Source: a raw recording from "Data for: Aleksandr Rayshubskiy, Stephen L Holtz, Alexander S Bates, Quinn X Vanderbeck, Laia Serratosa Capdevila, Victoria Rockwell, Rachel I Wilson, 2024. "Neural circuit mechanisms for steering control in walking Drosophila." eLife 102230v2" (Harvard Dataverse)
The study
The paper concerns neural circuits for steering in walking Drosophila. This imaging set has 177 trials of 60.5 s from four experimental and four control flies. File labels suggest GCaMP6f in E-PG compass neurons and pump puffs, presumably ATP, meant to activate P-EN1 neurons through the ATP-gated channel P2X2; controls apparently lack the P-EN1 driver. These details are inferred.

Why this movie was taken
It is one trial of the set (experimental fly 17, trial 9), not chosen for its content, so it may be uneventful. It is two-photon imaging of the central complex in a living fly, probably tethered on a ball. Top: green, channel 1 (inferred GCaMP6f, brighter with more calcium); magenta, red detector, source unknown. Bottom: green dF/F of the same field, black-red-yellow-white for 0 to 3.8, relative to each pixel's 20th percentile. 250 frames, 0.2421 s each. Inferred puffs at 3.3, 13.1, 33.0, 45.9 and 59.0 s; substance, dose and site unrecorded. Each frame averages 3 volumes of 16 planes, so depths overlap; smoothed, no motion correction, so brain movement can change dF/F. The neuropil is unnamed and may leave the field; orientation and scale are unknown. Walking is not shown.

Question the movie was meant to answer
Does the level or location of the green signal change over the trial, and is any change related in time to the puffs?

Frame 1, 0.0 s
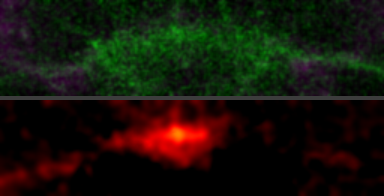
The compass network already holds one local patch of activity, before the first puff inferred at 3.3 s. The signal is presumably GCaMP6f in E-PG neurons, so it reports calcium in their processes. GCaMP6f fluorescence outlines a broad arch of neuropil with thinner extensions at its flanks. Relative to each pixel's own low level, calcium is highest near the middle of the arch, roughly two-fold above baseline, and spreads more weakly toward one flank, while much of the opposite half is near baseline. That pattern fits a single E-PG bump, although overlapping depths and the unnamed neuropil leave its compass angle unreadable.

In other work, E-PG dendrites tile the ellipsoid body, and their axons reach the protocerebral bridge and gall. Local excitation and broad inhibition sustain one bump, which tracks heading. P-EN neurons receive E-PG input in the bridge, combine it with turning signals and project back with an angular offset, so the more active side pushes the bump round.

The experiment probably tests this push: ATP would open P2X2 channels in P-EN1 neurons and depolarise them, perhaps displacing the bump. Because a fly's own turns also move it, and walking is not shown, a shift will need to follow puffs repeatedly to implicate them.

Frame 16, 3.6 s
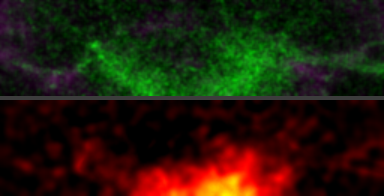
The activity patch steps off along the compass ring, then weakens and shifts about before the puff inferred at 3.3 s. E-PG calcium leaves the top of the arch for one flank by 0.5 s, spreads lower and fades almost to baseline by 1.9 s. A weak patch shows briefly on the opposite upper flank at 2.2 s. A stronger one then stands low on the first flank at 2.7 to 2.9 s, and this is already subsiding by 3.4 s.

The opening step suits a bump moving round a ring-shaped neuropil such as the ellipsoid body, probably driven by the fly's turning. The later shifts could be a weak bump drifting or jumping, as in other work during slow walking or rest, or activity partly beyond the field.

By 3.6 s, about 0.3 s after the puff, calcium jumps within one frame across the lower neuropil and peaks beyond its midline, where it had been near baseline. Because the earlier patch was fading, this is a separate rise that ATP-driven P-EN1 input could have started. A turn at that moment could do the same.

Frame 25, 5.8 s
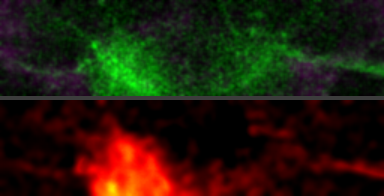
The compass network intensifies its bump on the flank opposite the earlier route, then carries it back through the lower ring to the original flank. E-PG calcium peaks at 3.9 to 4.6 s, reaching the top of the dF/F scale, with the adjoining thin process brightening too, presumably neurites linking ring and output neuropils. It weakens through 5.3 s, lies faintly across the lower midline at 5.6 s, and by 5.8 s the first flank is strong while the opposite one is near baseline. The neuropil outline holds its place, so brain movement alone cannot explain the switch.

The surge peaks 0.6 to 1.3 s after the puff, early enough for P2X2-driven P-EN1 input to have driven it. The return could be a rebound or a fast turn. The band across the lower midline favours a sweep over a jump, although the lowest part of the neuropil runs out of the field. The bump therefore does not circle steadily one way: it goes back the way it came.

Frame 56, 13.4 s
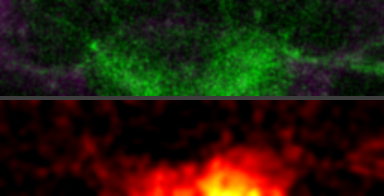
The compass bump strengthens and fades without changing sides, recovers there, then moves to the opposite flank just after the second puff, inferred at 13.1 s. E-PG calcium peaks on the original flank at 6.3 s, is still high at 7.0 s, weak by 8.3 s and, after a brief partial recovery, near baseline at 9.7 s. It returns faintly at 10.9 s and more clearly on that flank at 12.1 s. GCaMP6f decays faster than this, so the fall probably reflects reduced firing, perhaps while the fly rests. Recovery at the same place suits a weak bump held by the ring's recurrent circuitry, though activity outside the field remains possible.

At 13.1 s the bump still sits on the original flank. By 13.4 s, about 0.3 s after the puff, calcium is strong across the lower neuropil and highest toward the opposite flank, while the bright landmark on the neuropil's edge stays put. A similar pattern stood at the same delay after the first puff. The move thus begins at or just after the puff both times, which strengthens the case for P2X2-driven P-EN1 input, although a turn could do the same.

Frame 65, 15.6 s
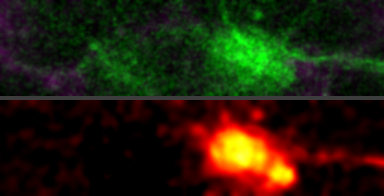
The compass bump surges, weakens, then re-forms as a compact patch higher on the flank it had just reached. E-PG calcium peaks at 13.6 to 14.1 s, at the top of the dF/F scale, and points along that flank's neurite brighten too. By 14.6 to 14.8 s it is weaker and spread along the lower neuropil. From 15.1 s it concentrates higher on the flank while the other half falls to baseline, as expected if broad inhibition leaves one winning site.

The surge, 0.5 to 1.0 s after the puff, matches the first puff's delay and flank, strengthening the case for P2X2-driven P-EN1 input. The aftermath differs: about 2.5 s after the first puff the bump had switched sides, whereas now it stays. That later switch was therefore not a fixed rebound; turning or the fly's state could set the outcome. As the bump steps up the flank, the forked neurite's upper branch goes quiet and its middle line brightens. Different E-PG cells have probably taken over, because the brain itself barely shifts in the plane of the image.

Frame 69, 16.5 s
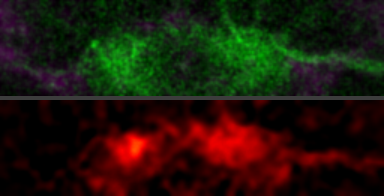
The compass network hands its bump from one flank back towards the original one. E-PG calcium peaks near the top of the dF/F scale at 15.8 s, then falls by more than half by 16.5 s, mostly in the last step, as the opposite flank rises from near baseline and becomes the slightly stronger site. The fall is about as fast as GCaMP6f clears, so firing there probably dropped sharply, perhaps because the growing site recruits inhibition that silences the old one.

Activity reaches the top of the arch by 16.0 s, before the original flank rises, and weakly links the two at 16.5 s. That order favours a fast sweep along the top. Two separated peaks could also be a jump, and each frame's averaging could blur either. Brain movement cannot readily explain opposite changes on the two flanks.

This is about 3.4 s after the puff. The first puff was also followed by a return, but sooner and through the lower ring, whereas this one crosses the top. One fixed rebound would not produce both routes, so turning is the likelier cause.

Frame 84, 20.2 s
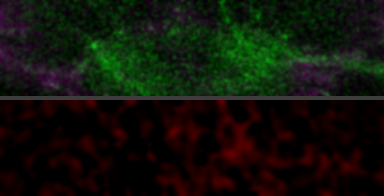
The compass network completes the handover to the original flank, then runs down to a quiet state. By 17.0 s E-PG calcium on the opposite flank and its neurite is near baseline, leaving the original flank as the only clear site. This supports competition through broad inhibition. The winner does not last, however: it almost drops out at 17.5 s, partly recovers by 18.0 s and is near baseline by 18.5 s, probably because excitatory drive falls, perhaps as the fly slows or rests.

A weak burst begins on the opposite flank at 18.7 s and by 19.0 s engages both flanks, still more strongly the opposite one. By 19.4 s only faint activity remains, slightly favouring the original flank, and it has almost gone by 20.2 s. Unlike the earlier pause, no stable site is evident, so the ring may be too weakly driven to hold one, though a bump outside the field remains possible.

Quiet followed the first puff after about 6 s too, but a fade also preceded it. The quiet therefore need not be a P2X2 after-effect.

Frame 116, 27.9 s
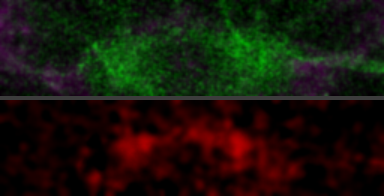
The compass network wakes from its quiet state and its bump swings between the flanks through the lower ring, with no puff near. E-PG calcium is minimal at 21.4 s, then forms a compact patch on the upper opposite flank at 22.1 to 22.4 s. It drops to weak activity on the lower flanks at 22.8 s and stands on the original flank from 23.1 s, strongest low down at 23.6 s. It then wanes: both lower flanks are active at 25.3 s, and only the opposite flank at 26.7 s. By 27.9 s weaker activity lies along the top of the arch, with a faint peak on each side.

That order suits a turn that reverses, taking the bump down one flank, through the lower ring to the other, and back again. The two-lobed stages could instead be one site fading as another grows, and some steps are unresolved.

This begins about 9 s after the last puff, so the network can probably change flank without P2X2 drive, perhaps through the fly's own turning. A flank switch alone is therefore weak evidence for a puff effect. The strong surge low on the opposite flank remains better evidence, since dF/F averaged there stays below about 0.8, against more than 3 after both puffs.

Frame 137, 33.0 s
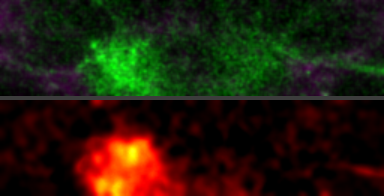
The compass bump nearly disappears, re-forms on one flank, then switches to the other and surges as the third puff, inferred at 33.0 s, arrives. E-PG calcium is near baseline at 29.6 s. A patch then grows at 30.6 to 31.3 s on the flank away from the bright edge landmark. By 32.1 s that flank is almost silent and the landmark side is active, so the handover took under 0.8 s. Weak activity along the top of the arch at 31.3 s hints at one route, while the high calcium at the lower edge at 32.1 s fits the other; a jump is also possible.

By 33.0 s the winner is one compact, intense patch, with the rest of the ring near baseline, as expected from local excitation and broad inhibition. The switch came about 1 s before the puff, so P2X2 cannot have caused it. Calcium then sagged a little and doubled only at 33.0 s, in the frame that overlaps the puff. Earlier puffs took at least 0.2 s to act and raised calcium elsewhere, so turning or stronger walking is the likelier cause of this last rise. Surges on the landmark side can thus arise unaided, which those low on the other flank have not yet done.

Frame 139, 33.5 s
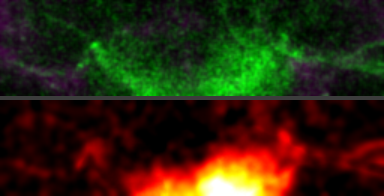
The compass bump leaves the landmark side within half a second of the third puff and re-forms strongly on the other flank. E-PG calcium there is near baseline at 33.0 s. By 33.3 s the old patch has weakened and activity bridges the lower neuropil, with a new peak beyond the midline. By 33.5 s that peak reaches the top of the dF/F scale while the old upper flank is nearly silent. The bridge favours movement through the lower ring, although a jump blurred by averaging and calcium decay remains possible.

This is the cleanest puff-related change so far, because the move reverses the preceding state and starts about when the puff does. A lower-neuropil surge has now followed all three puffs. In other work, activating P-ENs with P2X2 in part of the bridge relocated the bump; the same probably happens here. A turn could also do it. The new neurite branches probably belong to E-PG cells in the newly active sector, since the brain shifts too little in the image plane to move the bump; a change in depth cannot be ruled out.

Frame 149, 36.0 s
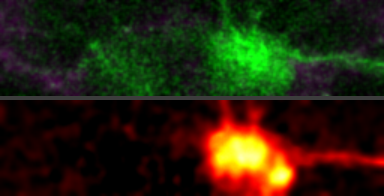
The compass bump surges on the lower flank away from the landmark, then slides up that flank. E-PG calcium peaks at 34.0 to 34.3 s, about 1 s after the puff, with some activity still reaching across the lower neuropil. By 34.7 s it has dropped sharply. From 35.0 s the patch moves up the flank without a break and strengthens again by 36.0 s, while the landmark half is at baseline from 35.2 s.

This closely repeats the second puff's sequence, on the same flank and at similar delays, and the bump began on the landmark side in both cases. A reproducible sequence is harder to attribute to chance turning, so P2X2-driven P-EN1 input is the likelier trigger. The upward step probably reflects the ring settling through recurrent excitation and inhibition as the drive ends, or a turn.

The forked neurite again becomes a single line, as after the second puff: its upper branch dims as the lower ring empties and its middle line brightens as the upper flank fills. That handover between neurites supports recruitment of new E-PG cells rather than brain movement.

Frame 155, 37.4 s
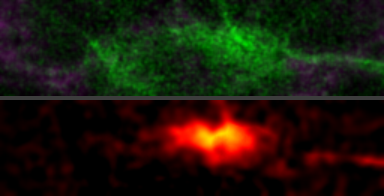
The compass bump now travels smoothly over the top of the arch, back towards the landmark side, while its activity wanes. E-PG calcium peaks at 36.2 s on the flank away from the landmark. The lower outer part of the patch then fades, mostly after 36.7 s, while its leading edge extends across the top. By 37.4 s the peak is roughly halved and sits nearer the midline. The vertical neurite holds its place, so brain movement cannot explain the shift.

Decline behind and gain ahead are what asymmetric input, such as P-EN drive during a turn, would produce. This favours a sweep over a jump for the similar return about 3.4 s after the second puff. Since the third puff, lower ring, far flank and top now form one consistent direction of travel, so the upward step was probably part of a rotation rather than simple settling. Lingering P2X2 drive or the fly's turning could sustain it; the falling calcium suggests that excitation is weakening.

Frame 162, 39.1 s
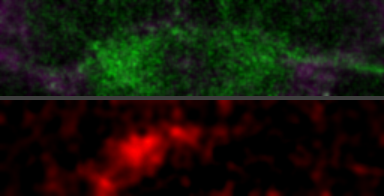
The compass bump completes its sweep over the top of the arch and starts down the landmark flank, bringing it back roughly to where it stood before the third puff, about one circuit in 6 s. E-PG calcium peaks near the midline at 37.9 s, then spreads onto the landmark flank by 38.4 s as the opposite side empties. By 39.1 s a weaker, broader patch occupies that flank, with a second spot lower down.

The neurites follow the same order: the vertical process on the trailing side fades while one nearer the midline lights up, from 37.7 s. This suggests that successive E-PG groups are recruited, which brain movement cannot mimic.

The brief recovery at 37.9 s means I called the decline too early; the marked loss comes afterwards. Steady rotation this long after the puff fits continued turning by the fly better than brief P2X2 drive, though lingering ATP is possible. The weakening may mean the turn is slowing.

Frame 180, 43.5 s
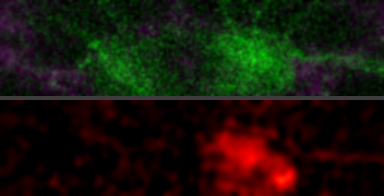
The compass bump reverses and swings back and forth over the top of the arch, with no puff near. From the landmark flank at 39.1 s, E-PG calcium shifts to the top by 39.8 s and onto the upper far flank by 40.6 s. It crosses the top again at 41.1 s, is weakly back on the landmark flank at 41.3 s and almost gone at 42.0 s, then clear again from the top to the far flank at 42.8 s. By 43.5 s it occupies only the far flank, reaching its lower edge. The neurite entering the upper far flank brightens at 40.6 and 42.8 s, supporting recruitment of successive E-PG groups.

Lingering P2X2 drive with a fixed directional bias would not readily produce repeated reversals, so alternating turns by the fly are likelier, with P-EN input favouring first one direction, then the other. The dim phase could be a pause, during which a faint trace stays at the top. The rotation I called steady therefore ended by about 39 s.

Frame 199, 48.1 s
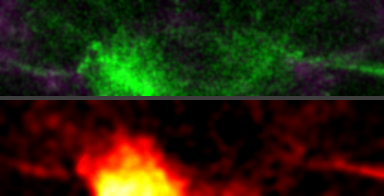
The compass network surges from near quiet just after the fourth puff, inferred at 45.9 s, then sends its bump through the lower ring to the landmark flank. E-PG calcium fades by 44.2 s, returns weakly on the landmark flank at 44.7 s, and from 45.2 s only faintly on the far flank. It stays faint at 46.2 s, rises steeply there by 46.4 s, and by 46.7 s the lower far flank is at the top of the dF/F scale. The patch slides to the lower midline by 47.6 to 47.9 s and occupies the landmark flank by 48.1 s, leaving the far flank near baseline.

All four puffs have now been followed within about 1 s by a strong surge on the lower far flank, here without strong prior activity. That supports P2X2-driven P-EN1 input fixing where the bump forms, although a walking bout triggered by the puff remains possible.

The later path is not fixed: this one runs opposite to the third puff's, which weakens my case for a reproducible sequence. It repeats the first puff's route and ending, so turning probably sets the direction.

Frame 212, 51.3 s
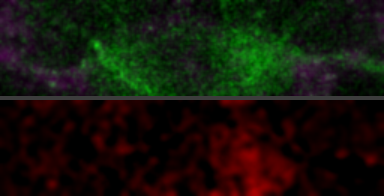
The compass bump stays on the landmark flank but its strength swings, then it collapses there as weak activity appears on the far flank. E-PG calcium falls from 48.1 to 49.1 s while its peak moves up the flank, and by 49.6 s a weak extension reaches the top of the arch. That advance fails: by 50.3 s the patch is strong again and extends to the lower edge. It drops sharply by 50.8 s, leaving mostly low activity, and by 51.3 s only a faint far-flank patch remains, strongest low down.

The order hints at travel through the lower ring, though a jump is possible. Recovery at the same site suits recurrent excitation holding the bump while drive varies, perhaps with walking.

The process beside the silent far flank is active at 48.1 and 50.3 s, so it may carry output from E-PG cells across the ring.

This switch, about 5 s after the puff, matches no earlier delay, so turning or weakening drive is likelier than P2X2.

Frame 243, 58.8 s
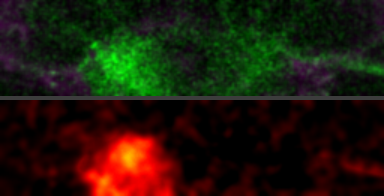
The compass bump swings repeatedly between the landmark flank and the top of the arch, then surges on that flank just before the fifth puff, inferred at 59.0 s. E-PG calcium is back on the landmark flank by 52.0 to 52.5 s and lies weakly across the top at 53.2 to 53.7 s. It then brightens sharply on the upper landmark flank at 54.4 to 54.7 s, returns weakly to the top at 54.9 to 55.2 s, and occupies the landmark flank again at 55.6 to 55.9 s. It flickers faintly there until a brief rise at 57.8 s. That order suits small turns that reverse, with P-EN input favouring one direction and then the other, though jumps between these moments are possible.

By 58.8 s the same flank holds one compact, strong patch while the far half is near baseline. This surge precedes the puff, so P2X2 did not start it; stronger walking or turning may have.

The process beyond the silent far flank brightens slightly at 52.5 and more at 58.8 s, as when this flank was active before. Output crossing the ring is expected, since E-PG wedges project to both sides of the bridge (PMC9477501).

The starting state resembles the third puff's, so P2X2 drive should now move the bump to the lower far flank within about 1 s.

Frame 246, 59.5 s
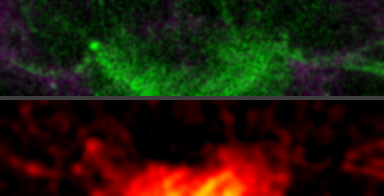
The compass bump leaves the landmark flank within about 0.5 s of the fifth puff and moves through the lower ring towards the far flank, as I predicted. E-PG calcium still fills the landmark flank at 59.0 s. By 59.3 s its upper part fades while the lower part stays strong, and weak activity appears on the lower far flank. By 59.5 s a broad band crosses the lower neuropil, with its peak just beyond the midline and the upper landmark flank nearly silent.

This ordered loss and gain suits a fast sweep, though two merging peaks could also be a jump. It closely repeats the third puff from a similar starting state, strengthening the case that P2X2-driven P-EN1 input pulls the bump to a preferred site; calcium is not yet at the top of the scale.

The far process's upper branch lights up again as the lower ring fills, as after the other puffs, so it probably belongs to E-PG cells of that sector. The brain shifts too little in the image plane to create the move, though a change in depth cannot be excluded. A startle turn also remains possible.

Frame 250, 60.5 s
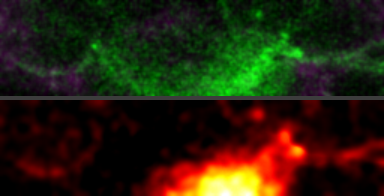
The compass bump completes its move and surges on the lower far flank, fulfilling the prediction for this puff. E-PG calcium reaches the top of the dF/F scale there by 59.8 s, stays high through 60.3 s and eases slightly by 60.5 s, while the landmark flank falls to baseline, as expected if broad inhibition silences it. The processes at that flank's outer edge brighten later, from 60.0 s, and stay high as the main patch eases. They lagged similarly after most earlier puffs, including the first, which had no upward step, so calcium probably builds up more slowly in those neurites.

All five puffs have now been followed within about 1 s by a surge at this site: four from the landmark flank and the fourth from faint activity on the far flank. Averaged over the lower far flank, dF/F exceeds 3 after every puff and otherwise stays below about 0.8. Although the bump also moves unaided and surges elsewhere, that consistency makes P2X2-driven P-EN1 input the likeliest cause. A puff-evoked turn remains possible without control flies or walking data.

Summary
E-PG compass neurons form a ring network in which local excitation and broad inhibition normally sustain one activity bump, and P-EN neurons can push it round. Here one dominant patch of presumed GCaMP6f signal usually moved over the visible arch, whose lower part leaves the field.

It shifted along the arch before the first puff and faded almost to baseline around 9.7 s, 18.5 to 21.4 s (with a weak burst at 19.0 s) and 44.2 s. It also moved unaided: between the flanks from 22.1 to 27.9 s, and back and forth over the top from 39.1 to 43.5 s, probably with the fly's turning.

After every inferred puff, calcium surged on the lower flank away from the landmark, starting about 0.2 to 0.6 s after the puff and peaking within about 1 s (4.1, 13.8, 34.0, 46.9 and 60.0 s). Later paths differed: the bump returned to the landmark flank through the lower ring after the first and fourth puffs (5.8 and 48.1 s), but over the top after the second and third (16.5 and 39.1 s).

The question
Yes: both level and location change throughout, and the lower far-flank surge is related in time to all five puffs. Averaged over that site, dF/F exceeds 3 after each puff and stays below about 0.8 except in the 3.6 s after puffs. The third and fifth puffs show it best: the bump sits on the landmark flank at 33.0 and 59.0 s, and calcium has shifted beyond the lower midline by 33.5 and 59.5 s. The fourth starts from near quiet.

Other trials partly support a P2X2 effect. The same fly's trial 8 repeats the surge at the same site after all six puffs, and fly 19 shows a lower-ring surge within about 1 s of all five. Fly 23 does not respond consistently. In control fly 01 the bump often visits the lower ring, but enters it within 1.2 s of only two of eight puffs, about as expected by chance; control fly 03 shows no clear bump and cannot decide.

The cause is therefore answered only partly. Switches, and surges on the landmark flank, also occur without puffs (22.4, 32.1, 58.8 s), puff times are inferred, and startle or turning could contribute. Brain movement is an unlikely cause: the red signal shifts by only about 1% of the arch's width in the image plane, though depth is unchecked. P2X2-driven P-EN1 input is likeliest, but needs more control flies and walking data.

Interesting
1. The surge always reached a similar site. Four puffs here began with the bump on the landmark flank, so they cannot separate a fixed position from a fixed rotation. The fourth began with faint far-flank activity, and one puff in trial 8 from near quiet, yet both ended at the same place. This favours a fixed position. Confidence is moderate: eleven puffs, but one fly. Moving the pipette along the bridge while decoding bump angle from the whole ring would test it: the site should move too.

2. The bump repeatedly collapsed, and by 12.1 s had re-formed on its earlier flank, whereas after the quiet at 20 to 21.6 s it re-formed on the other. The ring may hold heading at low activity, then lose it below some drive. Confidence is low, since activity may lie outside the field and the fly may have turned. Full-ring imaging with walking speed and a visual cue could compare angles before and after pauses.

3. The process beyond the far flank contains separate lines that follow different parts of the ring: the upper one the lower ring, the middle one the upper far flank, the lowest one mainly the landmark flank (48.1, 50.3, 58.8 s). Output crossing the ring is expected, since E-PG wedges project to both sides of the bridge (PMC9477501), but an ordered bundle would be informative. Confidence is moderate, because depths overlap. Single-cell labelling with plane-resolved imaging would test it.

